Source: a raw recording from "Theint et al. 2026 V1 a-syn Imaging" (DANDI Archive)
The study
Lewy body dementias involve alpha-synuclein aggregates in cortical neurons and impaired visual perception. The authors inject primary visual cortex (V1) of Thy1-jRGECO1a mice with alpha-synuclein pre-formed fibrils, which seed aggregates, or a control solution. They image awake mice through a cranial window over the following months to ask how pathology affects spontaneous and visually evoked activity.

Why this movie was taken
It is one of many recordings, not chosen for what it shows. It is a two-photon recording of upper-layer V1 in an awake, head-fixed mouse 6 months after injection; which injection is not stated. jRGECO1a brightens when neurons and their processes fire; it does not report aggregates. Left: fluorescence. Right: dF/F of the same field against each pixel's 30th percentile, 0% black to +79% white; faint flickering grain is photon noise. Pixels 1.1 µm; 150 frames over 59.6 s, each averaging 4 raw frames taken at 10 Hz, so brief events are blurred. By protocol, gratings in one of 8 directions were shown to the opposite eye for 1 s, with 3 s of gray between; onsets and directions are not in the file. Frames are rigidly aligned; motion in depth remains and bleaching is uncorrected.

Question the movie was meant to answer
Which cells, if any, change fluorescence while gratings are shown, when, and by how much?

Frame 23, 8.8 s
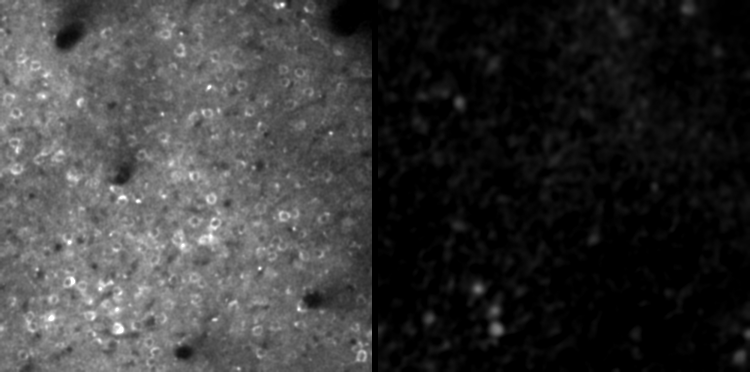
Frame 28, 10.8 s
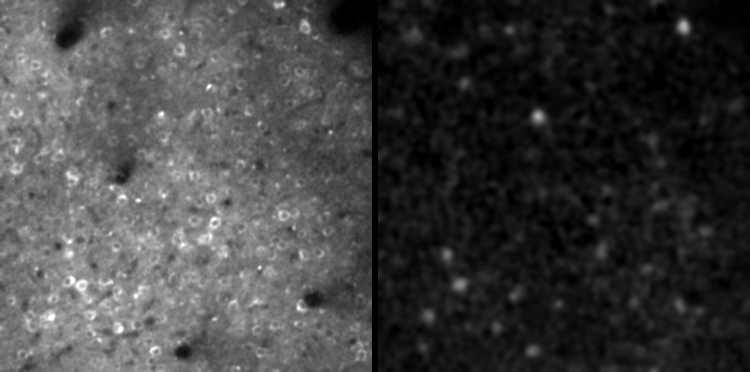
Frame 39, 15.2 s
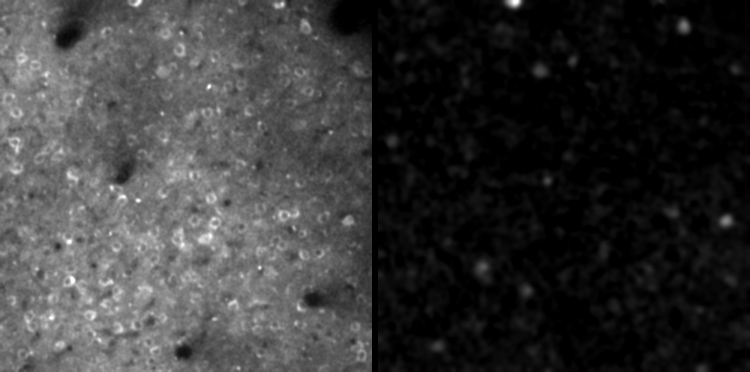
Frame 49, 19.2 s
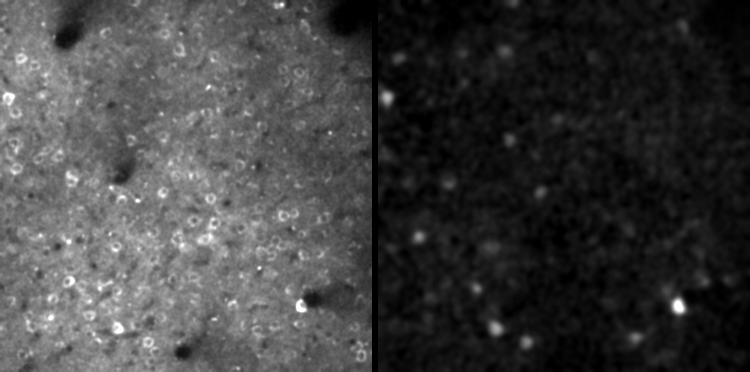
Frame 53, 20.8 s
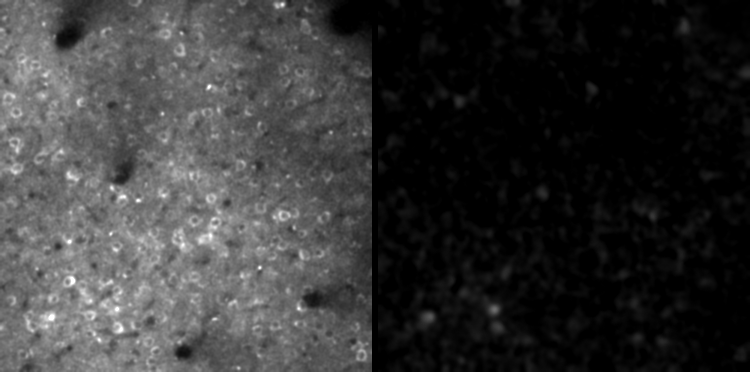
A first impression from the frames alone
The pattern at 8.4-8.8 s returns, weaker, exactly 12.0 s later at 20.4-20.8 s, after a neuropil rise both times. Seen: the spot just right of the upper-left neuron is raised at 8.4 and 20.4 s, another nearby spot at 8.8 and 20.8 s, and lower-left somata and the corner cell appear in both pairs. Neuropil peaks at 8.0 and 20.0 s, then collapses by 8.8 and 20.8 s. Inference: a match in identity, order and preceding neuropil rise at three stimulus cycles would suit a repeated grating better than any single cell's timing. The 30.4/54.4 s pattern is also 24.0 s, or six cycles, apart, so population similarity might recover the missing stimulus order. Residual activity in a few habitually active cells could also produce it.

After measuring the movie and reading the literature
Activity lookalike 12 seconds apart, no repeat shown
A small group of mouse visual-cortex spots is active together at 8 and 20 seconds, and also at 16 seconds; two of the eight spots keep time with a 4-second cycle, but the wider population gives no sign that the same grating was shown twice.

The deciding test, matching the two moments to the stimulus log, cannot be run: the files hold no onsets or directions. What follows rests on fluorescence alone.

The first reader saw spots at 8.4-8.8 s return at 20.4-20.8 s and suspected a repeated grating. Part of this is in the pixels. The spot right of the upper-left neuron rises by about 24% both times, and a second spot follows. The two whole-field rises just before are the largest of 14 cycles, as the reader noticed. The rest is looser: of eight spots, six reach 10% in the 20-s cycle, one lower-left spot hardly responds, another peaks later, and the upper-left neuron is silent.

Twelve seconds is not a special interval. Seven of the eight spots are also active at 16 s, and no other cycle but 8 and 20 s has more than four. Three such cycles exceed what independent spots would give (p=0.004), so this is a co-active group; because the spots were picked for being active, the p value is optimistic. Two of the eight are locked to 4 s even without the cycles in question (p<0.0001); the other six are not.

Across 179 ROIs the pair is ordinary: 17th of 105 same-phase pairs, 33rd without the named spots, and 28th-33rd once each cell's average over cycles is removed. A planted half-strength repeat would have ranked first, a quarter-strength one sixth; a weaker one could be missed. One measure leans the other way: a frame earlier, the pair is the best at its own lag, though 12th of 91 same-phase pairs.

The 4-s clock is real in the sense that 10 of 179, 24 of 51, 5 of 21 and 11 of 81 ROIs lock to it in the four grating movies, against 2 of 87 and 2 of 121 in the two black-screen movies. But after shared non-ROI signal is removed it survives only in this movie, so elsewhere neuropil, motion or blood-flow signals are not excluded. That the clock is the gratings is inferred.

A different pair, 24 s apart, is the strongest match in the movie and survives motion regression in weakened form. It may be a repeated direction, but similarity between segments exceeds shuffle without stimuli too.

Recurring co-active V1 groups are known (PMC8376248), as are repeatable grating responses (PMC8397766). The source paper could not be opened. Nothing here bears on alpha-synuclein. The cause of the co-activity, whether tuning, arousal or shared input, is untested.

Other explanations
1. Same grating direction at 8 and 20 s: about 10%. For: two spots match in identity and order; group co-activity exceeds chance (p=0.004). Against: whole-field rank 28-33 of 105, p about 0.25; better matches at 16 s and 28 s; a half-strength repeat would have been detected. A weak repeat (10% planted gives rank 18) would not.
2. A whole-field event (arousal, movement, vascular or brightness change) common to both times: about 25%, as main or partial cause. For: the two largest whole-field rises; non-ROI residual structure correlates for 22 vs 52 (0.30, 99.8th percentile) and tracks ROI similarity over all pairs (r=0.49); regressing it lowers 8 s vs 20 s to r=-0.14 to -0.28 at phases 0-4. Against: R_upL and the second spot are discrete and locked, and the number of locked ROIs here survives the regression (10 of 179). The regression can also remove real neuropil and dendrite signal.
3. Stimulus-independent ensembles: about 20% as partial cause. For: similarity between cycle-length segments exceeds shuffle in 2 of 2 spontaneous movies (SD ratio 1.65, 1.95; here 2.19; other grating movies 1.13-1.40). Against: the locking of two spots.
4. Independent chance overlap of active spots: disfavoured (p=0.004), but the spots were selected.
5. Projection, averaging or excerpting: single-plane data, no projection. Four-frame averaging gives exactly 10 frames per 4 s, but 2 of 2 spontaneous movies processed alike are not locked, so it did not create the clock. Averaging blurs order below 0.4 s. The excerpt (600 of 1500 raw frames) gives only 15 cycles, so it can create or hide apparent repeats. The black level (30th percentile) with uncorrected bleaching hides weak late signals. Duplicate frames rejected (23 vs 53 r=0.013).

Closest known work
Nearest: PMC8376248 (opened in passages). It compares two-photon V1 frames as population vectors and finds recurring co-active ensembles in spontaneous and evoked activity. Same: a small group recurring across frames. Different: single grating direction, random intervals, followed over weeks. Nothing new is left beyond one more example in one movie.
PMC8397766 (opened in passages): repeatable grating responses in awake mouse V1. Different: GCaMP6s, stimulus order known, many trials.
PMC11023696 (opened in passages): 0.25-Hz visual stimulation entrains vasomotion, a possible source of whole-field 4-s fluctuation. Different: vascular signal, oscillating stripes, trained mice.
PMC8643497 (opened for three words, which matched only references; abstract): alpha-synuclein seeding and cortical circuit dysfunction in vivo. Different: striatal seeding; no grating-repeat question seen.

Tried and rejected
Lag-averaged similarity peaks at multiples of 4 s, but 12 s is not a strong lag (-0.018; 20 s 0.069; 24 s 0.091). Most of the excess survives rolling each cell independently (0.0318 observed, null 0.0258), so it is mainly single-cell periodicity; the remainder is significant here (p<=0.0033) and in rec_16235802 (p=0.013), but also in one spontaneous movie (p=0.023) and not in two grating movies. Dropping the 25% most active ROIs keeps the lag pattern.
Population onset counts in rec_16235703 are not significantly modulated at 4 s (p=0.096), against per-ROI locking there (24 of 51).
Two claims of my first draft failed their checks in a check and are withdrawn: that the spots overlap by chance, and that the neuropil rise is not specific to these times. Also withdrawn: that a locked spot would match whatever grating was shown.

